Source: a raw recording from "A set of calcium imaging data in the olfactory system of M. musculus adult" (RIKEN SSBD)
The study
In vivo two-photon GCaMP imaging of the adult mouse olfactory system, from sensory neurons to mitral/tufted cells, comparing activity during nasal airflow and during odors at several dilutions.

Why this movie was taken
It is one trial of a concentration series that also includes guaiacol, other acetophenone dilutions and a blank. The mouse is tracheotomized, with artificial sniffing at one cycle per 0.6 s (inferred). GCaMP3 reports calcium in olfactory bulb mitral/tufted cells (dendrites in glomeruli, inferred). Odor: acetophenone 1:2700, read from the file label. Stimulus times are not recorded; onset at about 55 s is inferred from other trials in the series, and the offset is unknown. Both panels show the same 497 x 24 µm strip (0.66 µm per pixel, enlarged 3x). Top: fluorescence in gray. Bottom: dF/F against the mean of 48-53 s, blurred by 4 µm: black no change, red +30%, yellow +80%, white +150% or more, blue -25%, cyan -50%. There are 208 frames, 0.106 s apart, each the mean of 3 scans, covering 48.0-69.8 s of a 73 s recording. Motion and bleaching are not corrected and detector offset is not subtracted, so tissue shifts can also appear as colour. No breathing trace is supplied.

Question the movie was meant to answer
Does calcium in this strip change during the trial, and if so where, when and in which direction?

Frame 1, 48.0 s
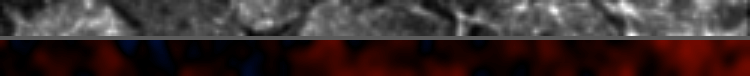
The strip probably crosses several glomeruli of the olfactory bulb, where the apical dendritic tufts of mitral and tufted cells receive sensory axons. GCaMP3 outlines rounded patches of fine-textured neuropil, parted by curved dark gaps that could be unlabelled cells surrounding the glomeruli, or blood vessels. Thin bright strands are probably labelled dendrites.

From other work, the axons entering one glomerulus carry a single odorant receptor type. They release glutamate onto the tufts, and the depolarised dendrites admit calcium, while periglomerular and granule cells provide inhibition. An odor therefore excites some glomeruli and can suppress others. Many sensory neurons also respond to airflow pressure, so artificial sniffing alone can drive rhythmic input. The trial asks how acetophenone at 1:2700 changes activity on top of that drive.

The tissue is now in its pre-odor state, about 7 s before the inferred onset. Calcium sits only a few percent above its baseline mean across much of the strip, with the clearest excess, about 10%, in the neuropil at the far end, and no glomerulus stands out as strongly active. This mild, broad elevation could be one phase of an airflow-driven cycle or spontaneous activity, but a single frame cannot separate these from slight tissue movement or early bleaching.

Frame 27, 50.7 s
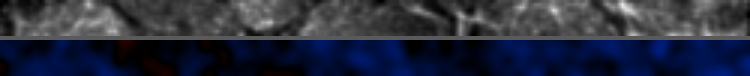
Still several seconds before the inferred odor onset, mitral/tufted dendrites across the strip rise and fall once every 0.6 s without settling in either direction. GCaMP3 crests near 48.1, 48.7, 49.3, 49.9 and 50.5 s and dips in between, mostly by only 5-10% either side of the mean. The period matches the inferred artificial sniff, so airflow acting on pressure-sensitive sensory neurons (PMC8007577) probably drives the swing. The widespread dip at 50.7 s is thus probably the approach to a trough of that cycle rather than odor-evoked inhibition.

Glomeruli differ: the bright patch near one end swings strongly, while its dimmer neighbour moves by only a few percent. The far end often crests one sample, about 0.1 s, before the bright patch, hinting at different phases. Outlines hold their places, with sideways movement at the sniff rhythm of no more than about 0.1 µm, though rhythmic change of focus could contribute. The reversals make bleaching an unlikely explanation for the initial elevation.

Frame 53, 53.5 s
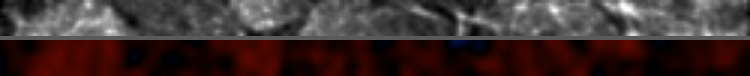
Mitral/tufted dendrites are still cycling around the same mean about 1.5 s before the inferred odor onset. GCaMP3 crests near 51.1, 51.7, 52.3, 52.9 and 53.5 s, with troughs midway between, mostly within about 10-12% of the mean. Ten successive crests at one spacing strengthen the case that airflow rhythmically drives the tufts.

The dim glomerulus beside the end patch keeps different time. At 53.1 s it stands about 6% up, and the next round glomerulus about 3% up, while the rest of the strip is already at or just below baseline; by 53.5 s the dim one is near baseline as the others crest. Because it also dips at 52.1 s, just after its neighbours' trough, a shifted phase fits better than simple opposition, probably from receptor-specific airflow timing or local inhibition. The branching strand keeps roughly the same time as the neuropil around it but swings less, so it gives no sign of a separate rhythm.

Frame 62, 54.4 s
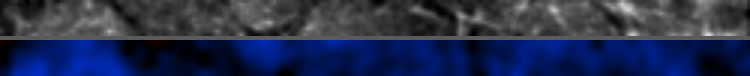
Still just before the inferred odor onset, the mitral/tufted dendrites pass through another full airflow-linked cycle. GCaMP3 is high across most of the strip at 53.5 s, low by 53.8 s, high again at 54.1 s and low at 54.3-54.4 s, so the period is close to the inferred 0.6 s sniff. The dim glomerulus beside the end patch lags in both cycles, staying near or slightly above baseline while its neighbours drop. The far end recovers first, at 53.9 s, while the end patch is still low. These repeatable offsets support glomerulus-specific timing.

The strip falls from high to low within about 0.2-0.3 s, which is quick for GCaMP3. The swing is only about 15-20% from crest to trough, however, and GCaMP3 decays of roughly 0.22-0.25 s have been measured in heart muscle cells (PMC4630588), so calcium could plausibly follow it. The rhythm alone still cannot exclude sniff-locked change of focus. The end patch's trough at 54.4 s, about 13% down, is hardly deeper than earlier ones and is probably cycle-to-cycle variation, not yet odor inhibition.

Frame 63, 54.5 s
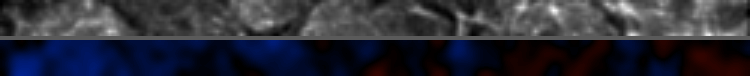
The mitral/tufted dendrites are climbing out of the trough of another cycle, still about half a second before the inferred odor onset, and they do so in sequence along the strip. Between 54.4 and 54.5 s, GCaMP3 at the far end and in the neighbouring round glomerulus goes from 7-10% below baseline to slightly above it. The middle reaches roughly baseline, while the end patch is still about 8% down. The dim glomerulus beside that patch instead slips slightly further, to about 4% below, as most others recover, which supports a phase lag of about 0.1 s rather than a failure to join the cycle.

Recovery from the far end first repeats the order of the previous cycle, so it is probably timing rather than an odor response. Receptor-specific airflow input could set such delays. A bright spot in the recovering glomerulus brightens without shifting sideways, which argues against lateral movement, but sniff-locked focal tilt could still produce part of the end-to-end gradient.

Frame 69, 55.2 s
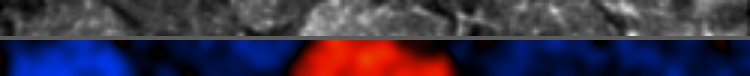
The mitral/tufted tufts of one central glomerulus, or two adjoining ones, have begun a strong calcium response at the inferred odor onset, probably because acetophenone is now driving their sensory axons to release glutamate. The strip first completes another cycle, high at 54.6-54.7 s and low by 55.0 s. GCaMP3 in this domain then goes from about 8% below baseline to about 5% above it at 55.1 s and, at 55.2 s, to about 25% above on average and 35% in its strongest part. The rise fills about 95 µm of neuropil and stops at the dark border, as expected for receptor-specific input, and outlines hold, so tissue movement is an unlikely cause.

The rest of the strip should be climbing toward its next high phase but stays low, with the end patch about 16% below baseline. In the no-odor trial of this series the same patch is already back to within a few percent of baseline at this moment. That suggests early odor-linked suppression, possibly through periglomerular or short-axon cells, or reduced sensory drive. One missed rise cannot separate these from cycle variability.

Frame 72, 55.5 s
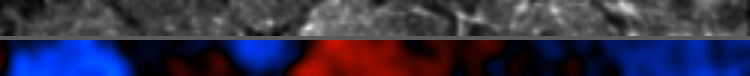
The mitral/tufted tufts of the central domain complete the first sharp burst of their probable odor response. GCaMP3 in the core peaks near 37% above baseline at 55.3 s, then falls to roughly 18% by 55.5 s. This timing fits one sniff's worth of acetophenone input, with receptor axon drive fading between inhalations; feedback inhibition may help end it. Halving in about 0.2 s is close to the fastest decay expected of GCaMP3, so input must have dropped sharply. The domain's two strongest spots rise and fall together, which favours shared input but does not prove a single glomerulus.

The end patch stays low through its expected high phase and sinks further, from about 16% to 22% below baseline, and the small round glomerulus beside the responding domain drops to about 13-18% below. In the no-odor trial the end patch still crests just above baseline at 55.3 s, which strengthens the case for odor-linked suppression over a mere delay. The dim glomerulus instead edges to baseline or above in places by 55.4-55.5 s, as in its earlier lagging cycles, and neuropil just beyond the dark border partly recovers, so the reduction is not uniform.

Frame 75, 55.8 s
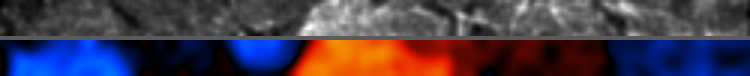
The mitral/tufted tufts of the central domain fire a second, larger burst, probably because the next sniff delivers more acetophenone to their receptor axons. GCaMP3 in the core climbs from about 18% above baseline at 55.5 s to nearly 50% at 55.7 s, then nearly levels off just above 50% by 55.8 s. Both bursts reach their high levels near the expected high phases of the airflow cycle. The second starts from leftover calcium, so summation probably adds to its height. A patch of neuropil along one edge of the domain rises later and only to about 15-20%, which could mark a weakly driven compartment or a second glomerulus.

The end patch is held about 24% and the small round glomerulus about 16-20% below baseline with almost no rhythm, as a second crest falls due. Cycle variability is therefore unlikely. In the no-odor trial the end patch also sinks at this time, to about 10% down, so part of the fall probably comes with the switch of air stream itself; the rest could be inhibition or lost drive caused by the odor. Neuropil beyond the dark border rises to about 6% at 55.8 s, which could be surviving airflow rhythm or the start of a response.

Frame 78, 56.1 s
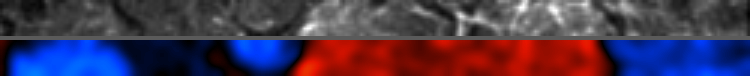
Mitral/tufted tufts in the neuropil beyond the dark border are now joining the probable odor response, while the central domain's second burst fades. Over 0.3 s, GCaMP3 beyond the border climbs steadily from about 6% to 22% above baseline across roughly 100 µm, as the central core falls from about 50% to 22%. These opposite courses on either side of the border point to separate glomeruli, the later one probably driven by a less sensitive or slower receptor input, or released late from inhibition. The rise is about twice the largest pre-odor crest there and peaks near the expected trough, so it is unlikely to be the airflow rhythm alone.

The end patch stays about 25% and the small round glomerulus about 17-22% below baseline, and the far end sinks from about 10% to 17% down. Such steady lows fit sustained suppression, though lost airflow drive there remains possible. The far end's fall is not a general effect of the air switch, because in the no-odor trial that region brightens at this time.

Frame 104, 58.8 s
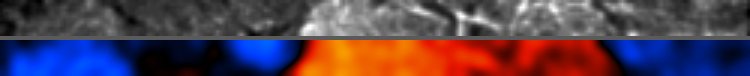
The mitral/tufted tufts have settled into a sustained, sniff-modulated response, probably because each inhalation renews acetophenone drive before calcium from the last has cleared. In the central core, GCaMP3 crests at about 55-60% above baseline at 56.3, 57.0, 57.6, 58.2 and 58.7 s and falls to 27-32% between. Peaks barely exceed the second burst, so there is little sign of further build-up or adaptation. The core now crests about 0.1 s earlier in the sniff cycle than before odor.

Neuropil beyond the dark border stays about 17-29% above baseline throughout, confirming it as a responder. It crests when the core is low, roughly 0.35 s after each core peak, although the two were in step before odor, which fits a slower glomerulus. The late edge compartment also reaches about 40%, so it is no longer weakly driven.

The end patch stays about 25%, the small round glomerulus about 18% and the far end 10-18% below baseline. In the no-odor trial the first two also fall, to about 13% and 10% down on average, but keep most of their rhythm, whereas the far end rises. Acetophenone therefore probably deepens a fall that the air switch begins, and adds the far-end loss. Lateral inhibition could do this, but in other mouse imaging, suppressed tufts nearly always received less glutamate (PMC8059884), so reduced sensory drive is at least as likely.

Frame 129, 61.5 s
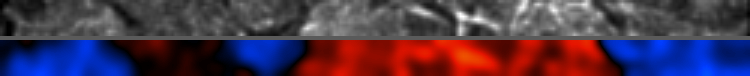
The mitral/tufted tufts keep following the probable acetophenone input sniff by sniff, about six seconds into the response, until the pattern begins to change near its end. In the central core, GCaMP3 still crests at about 54-61% above baseline at 59.4, 59.9, 60.5 and 61.2 s and falls to 27-30% between, so peaks show little adaptation. By 61.5 s it is at about 20%, the deepest trough since the response became sustained. That could mark weakening drive or cycle variation; the next peak must decide.

Neuropil beyond the dark border still crests in the core's troughs, near 59.1, 59.7, 60.3 and 61.0 s, which supports separate glomeruli.

The suppressed glomeruli start to recover first. The end patch stays about 20-27% below baseline until 61.1 s, then lifts to about 13% below by 61.4 s, and the small round glomerulus lifts from about 21% to 10% below, on the schedule of their airflow crest. The end patch's slow dip in the no-odor trial eases at the same moment, so the stimulus air stream probably ends here. The far end, about 11-19% down, keeps a weak rhythm at its pre-odor timing, which argues against complete loss of airflow drive there, though sniff-locked focal movement could contribute.

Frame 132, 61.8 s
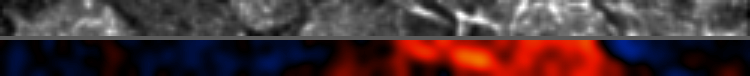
The odor response is probably ending. The central core's mitral/tufted tufts miss the peak expected near 61.7 s: GCaMP3 falls from about 20% above baseline to roughly 5%, with parts at baseline, while the side toward the dark border is still 10-20% up. The deep trough at 61.5 s now looks like the start of lost acetophenone drive rather than cycle variation.

The suppressed glomeruli complete their recovery in the same cycle. The end patch passes a trough about 19% below baseline at 61.6 s, shallower than its odor plateau, then reaches baseline by 61.8 s; the small round glomerulus goes from about 16% to 3% below. The far end recovers about 0.1 s earlier, as in pre-odor cycles, while the dim glomerulus slips slightly below baseline. This order suggests that airflow-driven rhythm is returning as inhibition lifts or normal flow resumes.

Tufts beyond the dark border stay about 25-28% above baseline, and the branching strand 35-40%. Their release from drive may simply lag, as their onset did. Because they remain active, their output alone probably did not sustain the suppression.

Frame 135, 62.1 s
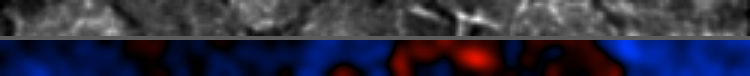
The acetophenone drive is now probably fading from the last responding tufts as the pre-odor, airflow-linked rhythm returns elsewhere. Beyond the dark border, GCaMP3 falls steadily from about 25% above baseline to within a few percent of it in 0.3 s. Bright spots there dim in place, so lateral shift is an unlikely cause. This is also the falling phase of the cycle, so the next peak must show how much odor drive is left. The branching strand falls too but stays about 15-20% up, perhaps because thicker dendrites clear calcium more slowly.

The end patch and small round glomerulus edge 3-4% above baseline at 61.9 s, then the patch drops to about 7% below by 62.1 s. The far end falls first, to about 13% below, and the dim glomerulus changes least, much as before the odor. The central core slips to about 6% below baseline, while its side toward the dark border is still slightly above it. A dip of this size is no larger than a pre-odor trough, so it does not yet show any after-inhibition. The renewed drop in the end patch is likewise probably rhythm, not returning odor suppression.

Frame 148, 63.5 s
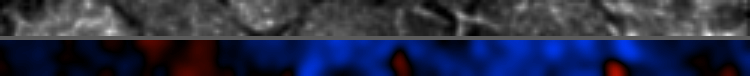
The glomeruli that acetophenone probably excited are now sinking into a sustained undershoot, while the end patch and small round glomerulus cycle again. In the central core, mitral/tufted GCaMP3 drifts down from about 6% to 12% below baseline, with little rhythm, even when the end patch and small round glomerulus crest at 62.5 and 63.1 s. Those crests are 0.6 s apart and reach roughly 5-10% above baseline, so airflow drive has returned there. The far end crests slightly earlier, at 62.4 and 63.0 s, and the dim glomerulus is slightly above baseline at 63.3-63.5 s.

Beyond the dark border, calcium goes from near baseline to about 15% below by 63.4-63.5 s, easing only partly at 63.1 s. The strand also loses its excess. Because the central low now outlasts two full cycles and spreads to the second responder, it is no longer an ordinary airflow trough.

Lingering inhibition, or adapted sensory axons answering airflow weakly, could explain this selectivity. Uniform bleaching would not, and in the no-odor trial these same domains keep cycling at or above their starting level. Slight tissue drift may contribute at the small persistent highs along dark borders, which that trial lacks.

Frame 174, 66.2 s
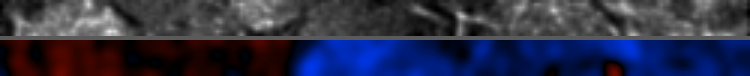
The after-odor split persists: glomeruli that acetophenone probably excited stay below baseline, while most of those it suppressed keep following airflow. In the end patch and small round glomerulus, mitral/tufted GCaMP3 crests about 9-13% above baseline at 64.9 s, dips 5-7% below at 65.8 s and crests again at 66.0 s, matching the 0.6 s cycle. The dim glomerulus climbs to 14% at 64.9 s, more than twice its pre-odor crests, then returns to baseline by 65.8 s, so part of its change is slower than the sniff. The central core stays about 11-19% down with little rhythm, about 4 s after its drive faded. Beyond the dark border a rhythm is already returning: tufts swing from about 16% below baseline to crests that improve from about 10% below at 64.2 s to 4% below at 66.0 s.

The sharp edge at the responding glomerulus favours glomerulus-specific after-effects, probably adapted sensory axons or lasting presynaptic inhibition of their release. The far end cycles well but only reaches about baseline at its best. Paired high and low patches flank the dark border, so slight drift probably contributes locally.

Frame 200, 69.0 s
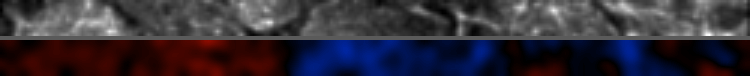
The after-odor depression is lifting unevenly: tufts beyond the dark border follow airflow again, while the core acetophenone responder remains held down. At the far end, mitral/tufted GCaMP3 rises only 2-3% above baseline at 66.6 and 67.2 s, falls to about 9% below at 67.6 s and is back near baseline at 69.0 s, so its cycle is nearly full-sized around a slightly lowered mean.

Tufts beyond the dark border touch baseline at 66.6, 67.8 and 69.0 s. The central core remains about 11-18% down, with swings of only a few percent, about 7 s after its drive faded. Longer depression in the stronger responder fits sensory axon adaptation or presynaptic inhibition. A general loss of signal is unlikely, since the no-odor trial shows none of this depression at the same time.

The end patch crests about 13% above baseline at 67.9 s and 11% at 68.4 s. The dim glomerulus stays high throughout and swells to about 14% at 66.7 s and 19% at 68.5 s. These swells span several sniffs, so they look like slow extra activity, perhaps rebound, rather than the lagging rhythm it showed before odor.

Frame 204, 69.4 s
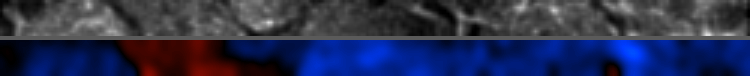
Most mitral/tufted tufts pass through the falling half of one airflow-linked cycle, about 7.5 s after the odor drive faded. GCaMP3 in the end patch crests about 10% above baseline at 69.1 s, 0.6 s after its last peak, then is about 7% below by 69.4 s. The far end drops first, already about 7% below baseline at 69.2 s. The small round glomerulus follows the end patch down, while the dim glomerulus stays about 8% up with little change, around a mean higher than before odor.

Tufts beyond the dark border rise slightly above baseline at 69.1 s and fall to about 11% below, so their rhythm is now clear. The central core only deepens, from roughly 10% to 16% below, in step with its neighbours. It probably receives some airflow drive again, around a mean still held down by adaptation or inhibition.

The deepest low, beside the dark gap, surrounds a bright spot that dims in place, but a small adjacent high persists, so focal movement may exaggerate it.

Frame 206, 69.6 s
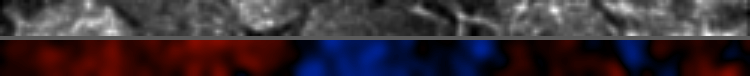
The mitral/tufted tufts enter the next airflow-linked high phase, probably as a new inhalation restores input to their sensory axons. From its trough at 69.4 s, GCaMP3 in the end patch returns to near baseline by 69.5 s and reaches about 8% above it by 69.6 s, still climbing toward a crest due one 0.6 s cycle after its last. The small round glomerulus follows. The far end and tufts beyond the dark border reach baseline at 69.5 s, then edge about 3% above it.

The central core also eases, from about 16% to 10% below baseline, supporting renewed weak drive around a depressed mean. A sharp edge still separates it from the small round glomerulus, so uniform bleaching cannot explain the contrast.

The dim glomerulus stays 8-9% up throughout, whereas before odor it dipped as its neighbours recovered. A phase lag alone cannot explain this: its mean is now raised, through rebound or slow spontaneous activity. The low beside the dark gap shrinks as its bright spot brightens in place, which fits calcium, though focal movement remains possible.

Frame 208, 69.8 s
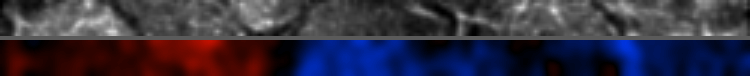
The mitral/tufted tufts crest and begin the falling half of another airflow-linked cycle as the movie ends, and they turn over in the familiar order. At the far end, GCaMP3 weakens at 69.7 s while the end patch is peaking near 12%. By 69.8 s the far end is about 6% below baseline, tufts beyond the dark border have dipped slightly below it, and the end patch has fallen to about 5% above. The dim glomerulus instead climbs to about 13%, on a mean that is clearly raised. The central core sinks again to about 14% below, still depressed about 8 s after its drive faded.

Across the trial, acetophenone probably excited the central glomerulus and, later, tufts beyond the border, which then undershot. The no-odor trial shows neither effect. It does show a shallower fall in the end patch and small round glomerulus over the same seconds, so the suppression there is only partly the odor's doing; the far end's fall is odor-linked. Glomerulus-specific edges and timing favour neural changes, but focal movement and slow drift remain possible local contributors, notably beside the dark gap, where the low deepens as its bright spot dims in place.

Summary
In other work, the sensory axons entering each olfactory bulb glomerulus carry one receptor type and excite mitral/tufted tufts, while local interneurons inhibit them. Before odor (48-55 s), GCaMP3 in most tufts cycled within about 10% of the mean every 0.6 s, probably through airflow-driven input, with glomeruli peaking at different times. At 55.1-55.2 s, acetophenone probably began driving the central domain. Calcium in its core rose to about 37% above baseline in the first sniff, then to 50-60% in later sniff-locked peaks with little adaptation. Tufts beyond the dark border joined by about 56.1 s and stayed about 15-29% up, cresting in the core's troughs. The end patch was held about 25% down, the small round glomerulus about 18% and the far end about 14%. The end patch and small round glomerulus began to recover at about 61.3 s, just before the central domain missed its next peak, and were back near baseline by 61.8-61.9 s. The central core then undershot by about 10-19% and was still down at 69.8 s, while tufts beyond the border regained their rhythm. All percentages include the detector offset, so true fractional changes are probably larger.

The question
Yes: calcium in this strip changes, in opposite directions in different glomeruli. It rises in the central domain from 55.1 s (55.2 s frame) and beyond the dark border from about 55.8-56 s (58.8 s frame). It falls in the end patch, small round glomerulus and far end over the same period. After about 62 s the pattern partly reverses: the excited domains undershoot while the end patch cycles around or above baseline (66.2 and 69.8 s frames) and the dim glomerulus drifts up to 10-19%. The series' no-odor trial supports acetophenone as the cause of the two rises, their undershoot and the far-end fall, because none of these occurs there. It also shows the end patch and small round glomerulus falling about 13% and 10% with no odor, so roughly half of their suppression probably comes from the switch of air stream or something else shared by the trials. Stimulus times remain inferred, one trial of each kind was compared, and small local changes at dark borders could be focal movement or drift.

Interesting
1. The central domain undershoots for about 8 s after its response, and tufts beyond the border recover sooner. The no-odor trial lacks it, and in the guaiacol 1:900 trial the end patch and small round glomerulus are excited instead and then undershoot by about 10%. The after-effect therefore probably follows whichever glomerulus was driven. I am confident of the undershoot, less of its cause: adapted sensory axons (habituation after 30 s of odor was mainly peripheral in PMC4585128), presynaptic inhibition or lingering postsynaptic inhibition. Imaging axon terminals and tufts together, with GABA-B blockade, would test it.

2. Suppressed glomeruli lose most of their airflow rhythm during odor, then regain it within about one cycle. In the no-odor trial the end patch sinks half as far and keeps about two thirds of its rhythm, so an air-switch effect and an odor effect probably add. My confidence in lateral inhibition is low to moderate, since suppressed tufts in other mice nearly always received less glutamate (PMC8059884). Repeated blanks with measured flow, glutamate imaging, then silencing short-axon or periglomerular cells, would separate these.

3. Neighbouring glomeruli keep different phases before odor: the far end crests about 0.07 s before the end patch and the dim glomerulus about 0.07 s after it, with steps at glomerular borders. Odor then shifts the timing, the core about 0.1 s earlier and the tufts beyond the border to about 0.35 s after it. This could reflect receptor-specific sensitivity to airflow and odor. My confidence is fairly good, because sideways sniff-locked movement is only about 0.1 µm, but axial movement is not excluded. Recording breathing, changing the sniff rate and imaging a calcium-insensitive fluorophore would test it.

